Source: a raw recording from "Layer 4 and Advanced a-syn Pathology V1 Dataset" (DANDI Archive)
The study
Alpha-synuclein preformed fibrils, which seed Lewy-like aggregates, were injected into mouse primary visual cortex (V1), and neuronal calcium was imaged there in living mice: layer 4 at 3-6 months (GCaMP8s), and advanced pathology at 11-13 months (jRGECO1a).

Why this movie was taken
It is one of many runs collected to follow V1 activity at the advanced stage; it was not chosen for its content and may be uneventful. Live Thy1-jRGECO1a mouse 1258, 12 months after injection; the file does not say whether it got fibrils or was a control. Two-photon imaging of jRGECO1a, a red calcium indicator in excitatory neurons that brightens when they fire; it does not label aggregates. The run is labelled DG, read as drifting gratings; stimulus times are not stored. Left: fluorescence, fixed contrast. Right: dF/F in the same field against each pixel's 30th percentile in this clip, black 0% to white +37%, dim pixels damped; fine speckle is noise, embossed edges are tissue motion. Imaged at 10 Hz, 4 raw frames averaged per frame (0.4 s), 150 frames, 0-59.6 s, cut from a longer run; rigidly aligned and smoothed in space and time, so brief events are blurred. No bleaching correction stated. Scale not recorded; view may be rotated or mirrored.

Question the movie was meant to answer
Which cells or regions of this V1 field change in calcium signal during the run, when, and are any changes local or shared?

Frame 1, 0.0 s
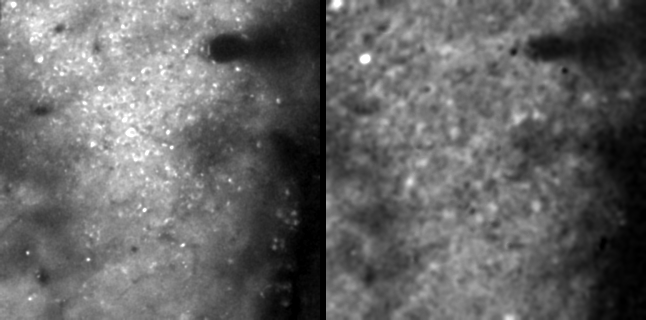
This is a patch of visual cortex in a living mouse, where excitatory neurons carry jRGECO1a, whose fluorescence rises when spikes open voltage-gated channels and calcium enters. In V1 generally, a drifting grating drives neurons tuned to its orientation and direction, while arousal and locomotion shift many cells together. The run can therefore separate private firing from shared drive, although without stimulus times or treatment group neither gratings nor synuclein pathology can be credited with a change.

Many labelled somata, some ring-shaped because the indicator is largely kept out of the nucleus, sit in a diffuse glow of dendrites and axons, the neuropil. Compact filled spots may be small bright somata or, in an old Thy1-jRGECO1a animal, lipofuscin or the lysosomal indicator known in these lines (PMC6181368). The dark oval with its trailing shadow is probably a blood vessel absorbing light.

At this moment one soma-sized source near the upper left is strongly active, at or beyond the +37% ceiling, while its neighbours are not, so that elevation is local. The neuropil is also broadly raised, by about 16-18% over its own low baseline, without a sharply bounded active patch. Shared activity could explain this, but so could early signal before bleaching or a small focal shift; later frames must decide.

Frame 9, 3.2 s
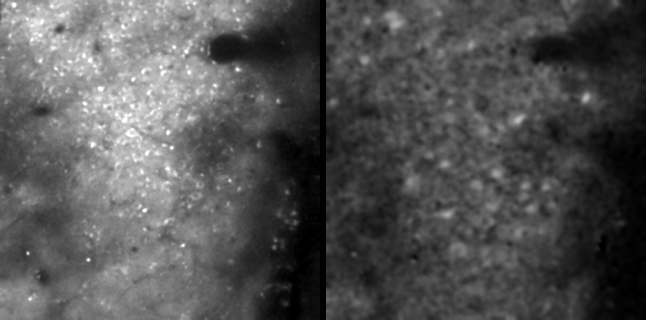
A sparse set of V1 neurons fires in a loosely overlapping burst, then falls quiet while shared neuropil activity sinks. The cell active at the start has decayed by 1.2 s. A second soma to its right has joined by 0.4 s, and by 1.2 s bright sources are scattered along the upper field, at the left edge and in a small group right of centre. They stay up for different lengths of time, so neurons are being recruited individually. A grating could do this through mixed tuning, but spontaneous firing would look similar.

In the lower centre, an elongated patch brightens with a thin straight line running from it by 2.0 s, probably calcium in a dendrite or axon lying in the plane.

Most sources have faded by 2.8 s, when another soma briefly lights mid-field. The neuropil rises slightly at 0.4 s and then falls broadly, which argues against bleaching alone and favours waning shared input, though a focal shift remains possible.

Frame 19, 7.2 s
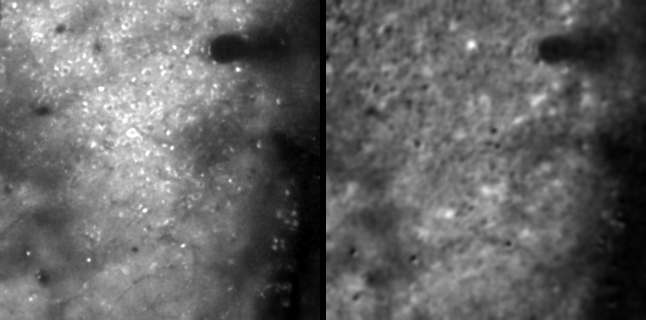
V1 neurons fire in a relay of changing small groups, the background recovers in the upper field, and then the lower field brightens abruptly. By 4.0 s a few scattered somata light up. The lower-centre patch seen earlier dipped near 3.2 s but never went out; it rises again to about 4.4 s and fades by 6.4-6.8 s, so this neuron or dendrite keeps firing while others take turns. By 5.2 s a largely different set has taken over, and by 6.0-6.4 s activity has moved on again, including cells in the upper middle and a pair above the vessel. Such turnover would fit differently tuned cells following changing gratings, but spontaneous ensembles could do the same. Another lower-centre soma is up at 4.0-5.2 s, dims, and returns at 6.8 s, so it can be recruited repeatedly.

The neuropil recovers from about 11% to 16% in the upper field between 5.6 and 6.4 s, eases at 6.8 s, and by 7.2 s the lower field jumps from about 10% to 16% while most lit somata fade. This recovery makes bleaching an inadequate explanation for the earlier fall. The pitted, embossed texture at this time shows that the tissue moved, but only by a few tenths of a picture element within the plane, which could not brighten one half of the field. Shared input arriving mainly in the lower field is the likelier cause; whether a grating, arousal or movement drives it is not recorded.

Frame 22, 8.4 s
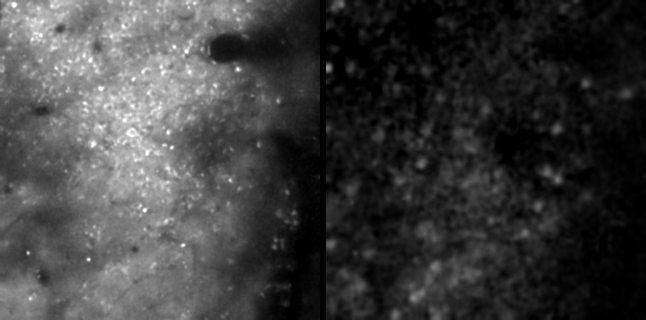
Many V1 neurons fire together at the crest of the shared event, which then collapses within about a second. At 7.6 s the neuropil is at its brightest, especially in the lower field (about 22%, against 17% above), and dozens of soma-sized sources have lit within one 0.4 s frame. Those cells include a row left of centre and others scattered below and to the right of the vessel. The cells lit at 7.2 s, in the upper middle and lower centre, fade as these rise, so the recruited set changes again.

By 8.0 s the neuropil is falling while the same somata still stand out, and by 8.4 s only faint remnants persist at those sites. Somatic calcium probably clears more slowly, or those cells fired longer. Real shared drive explains this best: discrete cells are recruited, and compact spots that do not take part keep nearly the same brightness through the rise and fall, as they would not if the focal plane had moved far. A grating or arousal could supply the drive.

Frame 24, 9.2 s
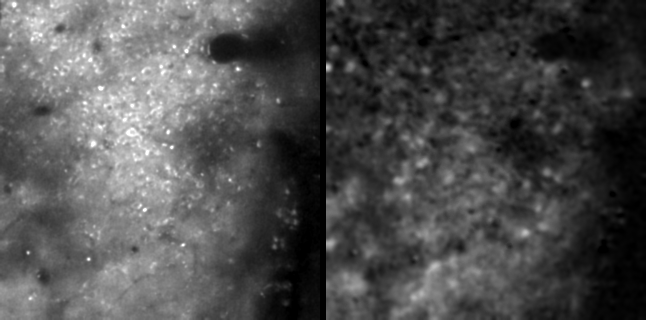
V1's shared signal bottoms out and then rebounds: the neuropil sinks further by 8.8 s, leaving only a few sources up, chiefly a small group right of centre, then brightens across most of the field within one 0.4 s frame. The rise is strongest in the lower half, as it was at the 7.6 s crest, so the same territory is probably receiving a second wave of common input, from arousal, locomotion or a stimulus change.

A cluster of somata left of centre stands out above this background at 9.2 s. At least one was lit at 8.4 s and had nearly faded at 8.8 s, which suggests renewed firing in some of the same cells, while the group right of centre no longer leads. That group, and a soma in the upper left that comes up at 8.8-9.2 s, brighten after the first wave has gone, as cells with a later response would.

The tissue has moved slightly again, so compact, stable spots carry paired dark and bright edges. The displacement is sideways and tiny, and the spots keep their brightness, so it does not account for the rebound.

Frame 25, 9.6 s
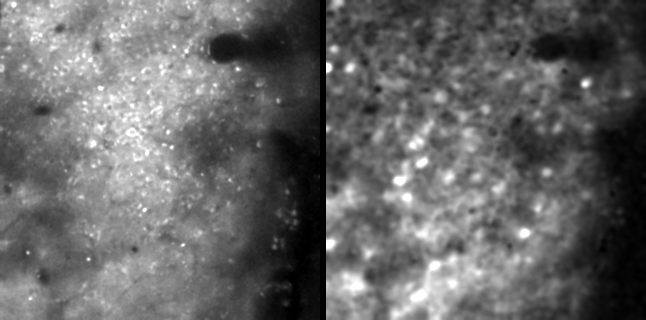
V1's second shared wave is now clearly neuronal: the cells that were only faintly up at 9.2 s surge together within 0.4 s, several reaching the +37% ceiling, while the neuropil keeps rising, most strongly in the lower field. A chain of somata left of centre leads, joined by single cells below the vessel, in the lower right and at the left edge. This is largely the set that fired at the 7.6 s crest, back less than two seconds later, so the two waves recruit one ensemble. Common input is probably pushing those cells into sustained or burst firing, with calcium accumulating.

In the lower centre, a bright soma-sized source has a thin process running from it, probably an active dendrite or axon.

Paired edges on the compact spots have faded, and those spots in the lower left stay nearly flat, as inert lysosomal indicator or lipofuscin would. A brightening confined to particular cells and regions beside unchanged spots is real shared drive, of unknown cause.

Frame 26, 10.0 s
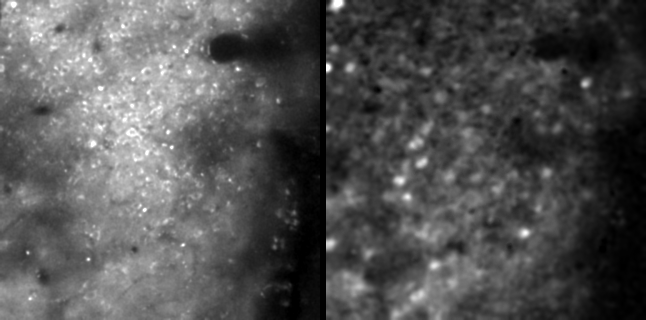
V1's second shared wave is ending: common input has probably dropped off, and calcium is being cleared across the field. The neuropil falls broadly within 0.4 s, including the lower field where it was strongest, while the chain of somata left of centre, the cell below the vessel and the one in the lower right dim but still stand out. This repeats the lag seen at 8.0 s, so slower clearance in large cell bodies than in thin processes, or longer firing in those cells, remains likely. Some of the somatic dimming may simply be the loss of neuropil light overlying each cell.

In the lower centre, the thin process fades almost into the background while its soma-sized source stays up, consistent with that difference.

One source at the upper left corner brightens strongly as nearly everything else falls, so its timing differs from the ensemble's: it is either independent or a late response to the same event. No new tissue movement accompanies the drop.

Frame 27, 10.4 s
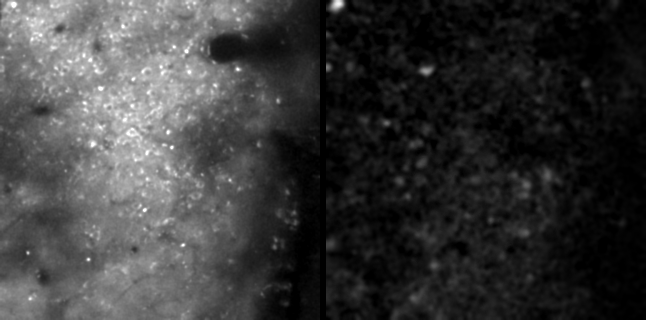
V1's second shared wave is over: common input has stopped and calcium has largely cleared, leaving the neuropil close to its low baseline across the whole field. The chain of somata left of centre, the lower-centre cell and the cell below the vessel have dropped to faint remnants at the same sites. They trail the neuropil by about one frame, as after the 7.6 s crest. The somata lose more signal than the overlying neuropil did, so their own firing has probably ended too.

Two sources in the upper left go against this. The one at the corner stays bright, and a second soma has brightened while its surroundings darkened. That second soma was also up at 8.8-9.2 s, in the gap after the first wave, so it may be a late responder, firing as the ensemble stops, rather than an unrelated cell. A small group right of centre remains weakly elevated, around where sources also outlasted the first collapse at 8.8 s, which points the same way: some cells respond later or longer than the main ensemble.

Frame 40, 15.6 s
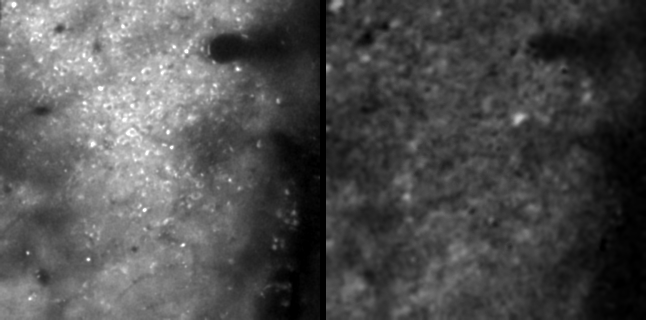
V1 returns to sparse, asynchronous firing for about five seconds, and then a third shared wave begins. With common input weak, single neurons take turns. The upper-left soma is nearly gone after 11.2 s and the corner source by 12.0 s, while a soma below the vessel is active from 11.2 to 12.8 s. From 12.8 s another soma right of centre and a few lower sources join; that soma becomes the brightest cell of the interval near 13.2 s and fades after 14.0 s. Two left-of-centre somata are up at 14.0 s, but only one remains at 14.8 s, so even neighbours follow separate time courses.

At 15.2-15.6 s the below-vessel soma, silent at 14.0 and 14.8 s, fires again. Repeated drive by a preferred grating could explain this, as could spontaneous bursting.

The neuropil swells mildly to about 9% in the upper field near 13.2 s, sinks to about 6% by 15.2 s, then brightens within one frame by 15.6 s, most in the lower field, where it goes from about 4% to 10%. The chain left of centre is only beginning to emerge, so common input seems to reach the neuropil slightly before those cells fire strongly, much as at 9.2 s. There is little movement, so this is probably the onset of another wave.

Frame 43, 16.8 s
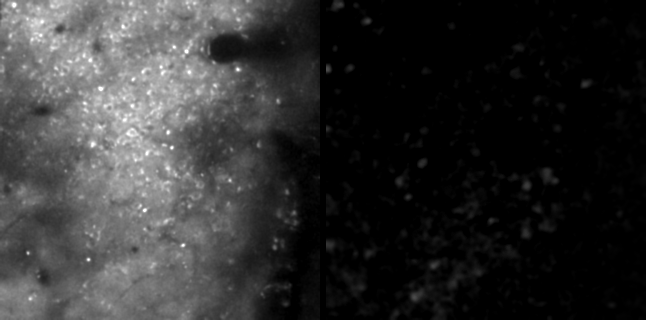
V1's rise at 15.6 s was the onset of a third shared wave, which recruits somata, crests at 16.0 s and collapses by 16.8 s. At the crest the chain left of centre, the lower-centre soma with its thin process and a cell below and to the right of the vessel surge together, while the neuropil again brightens most in the lower field. The return of that chain, prominent at 9.6 s, suggests a recurring ensemble coupled to common input. The soma just below the vessel, active at 15.6 s, instead fades, so its firing is separately timed.

By 16.4 s the neuropil is falling while the somata persist, and by 16.8 s only faint remnants mark them: the same lag for a third time. A small group right of centre again stays weakly up, strengthening the hint of later or longer responses there.

Most neuropil is now at or below its baseline, lower than before the wave began, so the wave is followed by an undershoot. Compact stable spots hold their brightness through it, which makes a brief suppression of ongoing activity likelier than a change of focus. Waves cresting near 7.6, 9.6 and 16.0 s are unevenly spaced, so arousal or locomotion remains as plausible as gratings.

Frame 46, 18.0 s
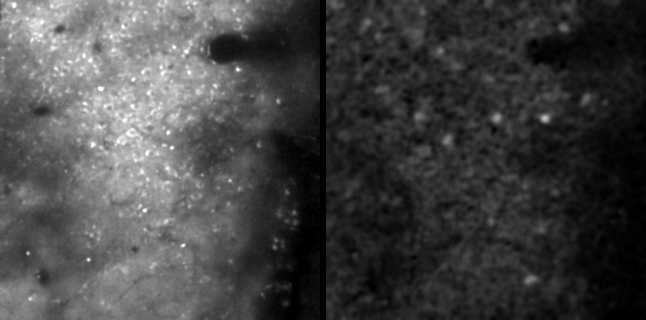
V1's background rises again within about a second of the third collapse, but this time single neurons lead it and the recurring ensemble stays out. Neuropil is still near its low at 17.2 s, when a soma just above centre is already faintly active. That cell peaks at 17.6 s alongside one below the vessel and a weaker one in the lower right. By 18.0 s it is dimming, while the below-vessel cell brightens further and a soma between the two joins, so these cells keep separate timing.

Neuropil lifts slightly at 17.6 s and broadly at 18.0 s, to about the level it had before the wave and more evenly than in earlier waves, which favoured the lower field. The chain left of centre is not recruited. This looks like recovery from the undershoot, with ongoing input resuming, rather than a fourth wave. Dark pits show a slight sideways movement, too small to lift the whole field. The group right of centre outlasts the third collapse only weakly, to about 17.6 s.

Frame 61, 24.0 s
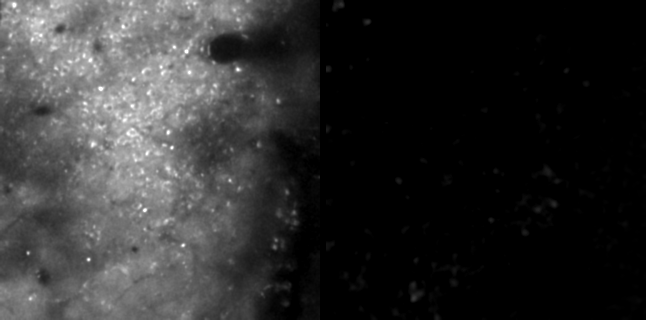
V1 stays in sparse, turn-taking activity for about four seconds, then produces another large shared wave that collapses completely. The rise at 18.0 s did not become a wave: neuropil eases by 19.2 s, when two adjacent somata below the vessel and one farther to the side are active, strengthening at 20.0 s. A largely new set takes over from 20.4 s, though one of the adjacent pair fires on to 22.4 s, and upper-left cells fire by 22.0 s.

From 22.8 s the lower field brightens, and at 23.2 s the left-of-centre chain fires together with many scattered somata, in a pattern closely resembling the earlier crests. Neuropil is again brightest in the lower field, where thin processes, probably dendrites or axons, stand out. This supports a recurring ensemble tied to common input, about seven seconds after the last crest, too few intervals to imply gratings.

By 24.0 s nearly all tissue is below baseline, leaving faint traces, notably right of centre, so an undershoot follows this wave as it did the third. Cells keep their outlines and only dim, which favours a true drop in calcium over a change of focus.

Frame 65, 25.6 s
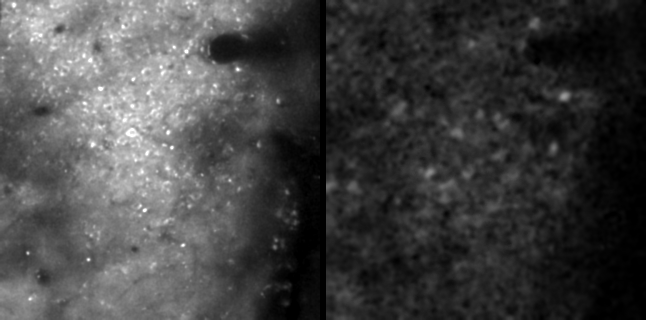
V1 climbs out of the undershoot over more than a second, a slower and more even recovery than the earlier abrupt surges. At 24.4 s most tissue is still below baseline, with weak neuropil signal returning first right of centre and in the lower field. It spreads broadly by 25.2 s and strengthens by 25.6 s, without the strong lower-field bias, ending near its level before the wave. Ongoing input is probably being restored.

Individual neurons join gradually. A soma below the vessel is faint at 24.8 s and brightens through 25.6 s, while several mid-field cells, including one left of centre, emerge with different timing. A ring-shaped neuron near the centre also begins to brighten at 25.6 s; its outline has not changed since the trough, so this is the start of firing and not a return of focus.

The upper-left corner source instead peaks at 24.4-24.8 s, when the rest of the field is lowest, and fades as the background rises. It also outlasted the 9.6 s wave, so it is probably not independent of the waves but linked to them with a delay of about a second.

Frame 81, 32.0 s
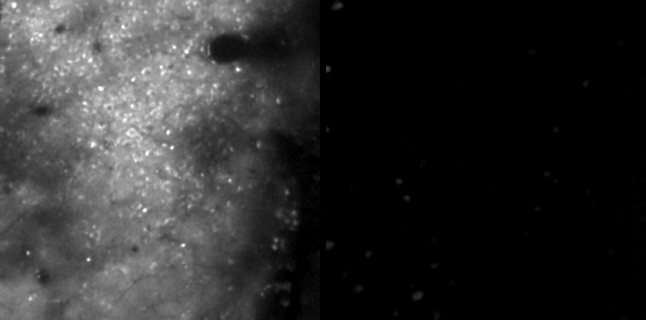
V1 returns to sparse, turn-taking activity, then passes through another shared wave into a field-wide undershoot. The ring-shaped neuron near the centre fires from 25.6 s and peaks at 26.8 s. A process running from it lights as well, probably a dendrite, while the surrounding neuropil dims, so this is local firing. Scattered cells near the vessel, at the left and in the lower right are also up. Most have faded by 27.6 s, when the upper-left soma active at the start of the clip takes over to 28.4 s, and other single cells follow through 30.0 s.

Neuropil brightens broadly by 30.8 s with few somata. At 31.2 s the lower field crests and the left-of-centre chain, the left-edge and lower-field cells and those to the right fire together, about eight seconds after the 23.2 s crest. At 31.6 s the somata still stand out while the upper field has already dropped to baseline, and by 32.0 s nearly all tissue is below baseline, with faint cell-body remnants left of centre and in the lower field.

The ensemble, the neuropil's lower-field bias, the somatic lag and the undershoot have now recurred as one package. The ring-shaped neuron keeps its shape in the trough, so a fall in activity is more likely than a focal shift.

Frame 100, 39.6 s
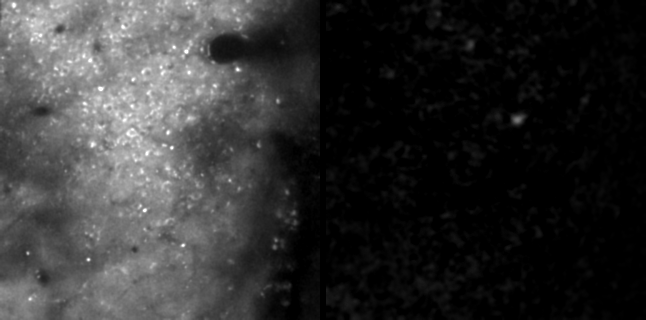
V1 recovers from the 32.0 s trough, passes through another shared wave and undershoot, then settles into sparse firing. Weak neuropil signal is back by 33.2 s, favouring the right, but at 34.4 s it lies mainly in the upper half while separate lower-field somata fire, so background and single-cell activity are not locked together. The upper-left soma and the cell below the vessel fire at 35.6 s, just ahead of the wave.

By 36.0 s neuropil is up broadly, strongest in the lower field, and at 36.4 s the whole recurring ensemble is lit: the left-of-centre chain, left-edge and lower-field somata and the cells to the right. This comes about five seconds after the 31.2 s crest, a shorter gap than the previous two. Only the somata remain at 36.8 s, and nearly everything is below baseline by 37.2 s, the usual undershoot.

The rebound at 38.0-38.4 s is more even. One very bright soma there sits among the chain cells but did not keep their timing, so it is probably a neighbour with its own drive. By 39.6 s that cell is silent and the neuropil low; an upper-field soma lingers faintly, and the below-vessel cell leads again, a local response.

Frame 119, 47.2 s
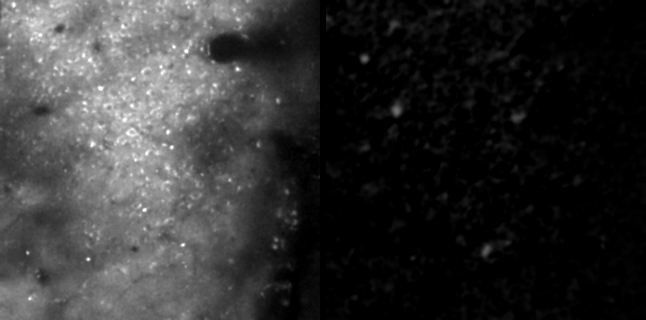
V1 alternates between its recurring ensemble and sparse, individually timed firing, now at a regular pace. Neuropil rises at 40.0 s, the ensemble peaks at 40.4 s, and by 40.8 s only the chain left of centre, the lower-field somata with their thin process, and cells at the left edge and right of centre stand out over tissue below baseline. Exactly the same sequence runs at 44.0, 44.4 and 44.8 s, and each is followed by an undershoot of several percent.

Between them, neuropil rises modestly at 42.0 s, favouring the upper left, with different somata active. By 43.2 s it falls, leaving chiefly one upper-left soma, which stays up into the 44.4 s crest. A rebound follows at 46.4 s, with a left-sided cell and a lower one active, and by 47.2 s the upper-left soma and the below-vessel cell from 39.6 s are active again.

The onsets of the last three waves are 4.0 s apart, and in most other grating runs of this dataset population activity also repeats about every 4 s. The waves are therefore probably paced by the stimulus cycle, although the earlier gaps were longer and stimulus times are missing. Such precise recall of the same cells, with stable spots unchanged, leaves little room for a focal shift.

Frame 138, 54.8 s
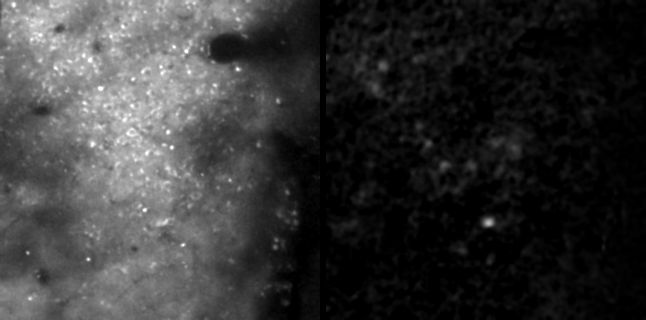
V1 moves through sparse firing into another wave of the recurring ensemble, then a field-wide undershoot. The cells active at 47.2 s have mostly faded by 48.4 s, when a soma between the vessel and the field centre leads. By 49.6 s a compact group of four somata right of centre and below is up with little surrounding neuropil, so nearby neurons probably share input or tuning without a wave. Almost all are quiet by 51.2 s.

At 52.0 s the lower field brightens and the chain left of centre lights with cells at the left edge and to the right. By 52.4 s these somata are at their peak while neuropil remains raised only in the lower left. The wave begins 7.9 s after the previous one, two cycles of the recent 4 s spacing, as if one cycle had failed to recruit the ensemble. By 52.8-53.6 s nearly all tissue is several percent below baseline. Slow bleaching may deepen this trough, but by 54.4 s background returns, mainly in the upper half, so it cannot be the main cause.

The brightest soma at 54.0-54.8 s matches the lowest of the 49.6 s group, so that cell fires again while the other three stay weak or silent: its repeat is local.

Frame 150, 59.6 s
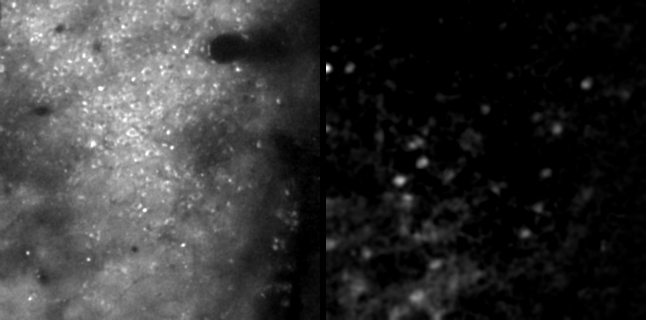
V1 quiets almost everywhere, then activity moves from one territory to another and the recurring ensemble fires once more as the clip ends. The cell leading at 54.8 s is essentially off by 55.6 s, when only a few separate somata remain, and by 56.4 s nearly all tissue is slightly below baseline, a milder low than those after waves. An upper-left soma fires at 57.2 s and a small cluster there at 58.0 s, with modest local neuropil signal. By 58.8 s neuropil rises instead in the lower left while the left-of-centre chain emerges faintly. At 59.2 s the lower field crests and the chain, lower-field somata, left-edge cells and scattered cells to the right are strong; at 59.6 s the somata hold while neuropil already fades and the upper field is below baseline, the usual lag.

A rise confined to the lower left, beside an unchanged upper field, points to regional shared input. This wave starts seven seconds after the last. Counted over the clip, nine of ten wave onsets fall within about one second of the same point in a 4 s cycle, the exception being the one near 9.2 s. Pacing by the gratings is therefore more plausible than arousal alone, but the one-second scatter and the off-beat wave leave room for an internal or state-dependent trigger.

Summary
Labelled excitatory neurons in this V1 field combine individually timed firing with ten bouts of shared drive. Activity begins with one strong soma at 0.0 s and small, changing groups until 7.2 s. Shared waves then crest near 7.6, 9.6, 16.0, 23.2, 31.2, 36.4, 40.4, 44.4, 52.2 and 59.2 s. Each recruits the same ensemble of about forty soma-sized sites: a chain left of centre, with cells at the left edge, in the lower field and toward the vessel. Neuropil brightens most in the lower field, the somata outlast it, and from 16.0 s on every wave followed to its end leaves an undershoot, with neuropil about 6-8% below its level before the wave, that recovers about two seconds after onset. Between waves, single neurons take turns, notably at 11.2-14.8, 17.6-22.4, 25.6-30.0 and 46.4-50.8 s. Common input, probably paced by the gratings, recruits the ensemble. The troughs are probably real falls in activity: cells keep their shape and compact stable spots stay within about 3% of their usual brightness. A slow decline of the background over the minute may include bleaching.

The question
The movie answers most of this. Changes are both shared and local. Shared: neuropil and the ensemble rise together in all ten waves, with a closely similar pattern of cells each time. Partly linked: the upper-left corner source and a small group right of centre tend to brighten about a second after wave onset, when the rest is falling (10.0-10.4, 24.4 s). Local: the upper-left soma at 0.0 s, the right-of-centre soma at 13.2 s, the ring-shaped neuron at 26.8 s, and the repeat firing of one cell from the 49.6 s group at 54.8 s. Tissue motion is a fraction of a picture element and explains the embossing, not the waves. Stimulus pacing is likely but unproven; arousal cannot be excluded, and nothing here reports pathology.

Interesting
1. The recurring ensemble is scattered among non-participating neurons. Wave onsets are 4.0 s apart at 36-44 s and about 5, 7 or 8 s apart elsewhere; nine of ten fall within about one second of the same point in a 4 s cycle, and most other grating runs in the dataset show activity repeating near 4 s. This could reflect shared tuning, since neighbouring mouse V1 cells differ widely in preference with only weak clustering (PMC4974656), or arousal coupled to the stimulus. I am confident of the repeat and moderately confident of the pacing; the 9.2 s onset is off the beat. Test: align neuropil-subtracted traces to grating and running times, and compare with darkness.

2. Somata outlast neuropil by about 0.3 s in every wave followed to its end, half-falling about 1.0 s after onset against 0.7 s. Thy1-jRGECO1a decays by half in about 0.1-0.2 s after visual responses (PMC6181368), so longer firing in these cells or slower clearance in cell bodies is more likely than the indicator alone. Confidence in the lag is fairly high, in its origin low, given the smoothing. Test: unsmoothed, fast imaging with simultaneous cell-attached recording.

3. Waves favour the lower field, and the undershoot is deepest in the upper field, while a few upper-left and right-of-centre cells brighten during it. Inhibition recruited by the ensemble, withdrawal of input, or a different retinotopic drive could explain the sequence; vessel dilation is less likely, as stable spots barely dim. Confidence is moderate for the order, low for the cause. Test: retinotopic mapping, interneuron imaging and a calcium-independent reference label.

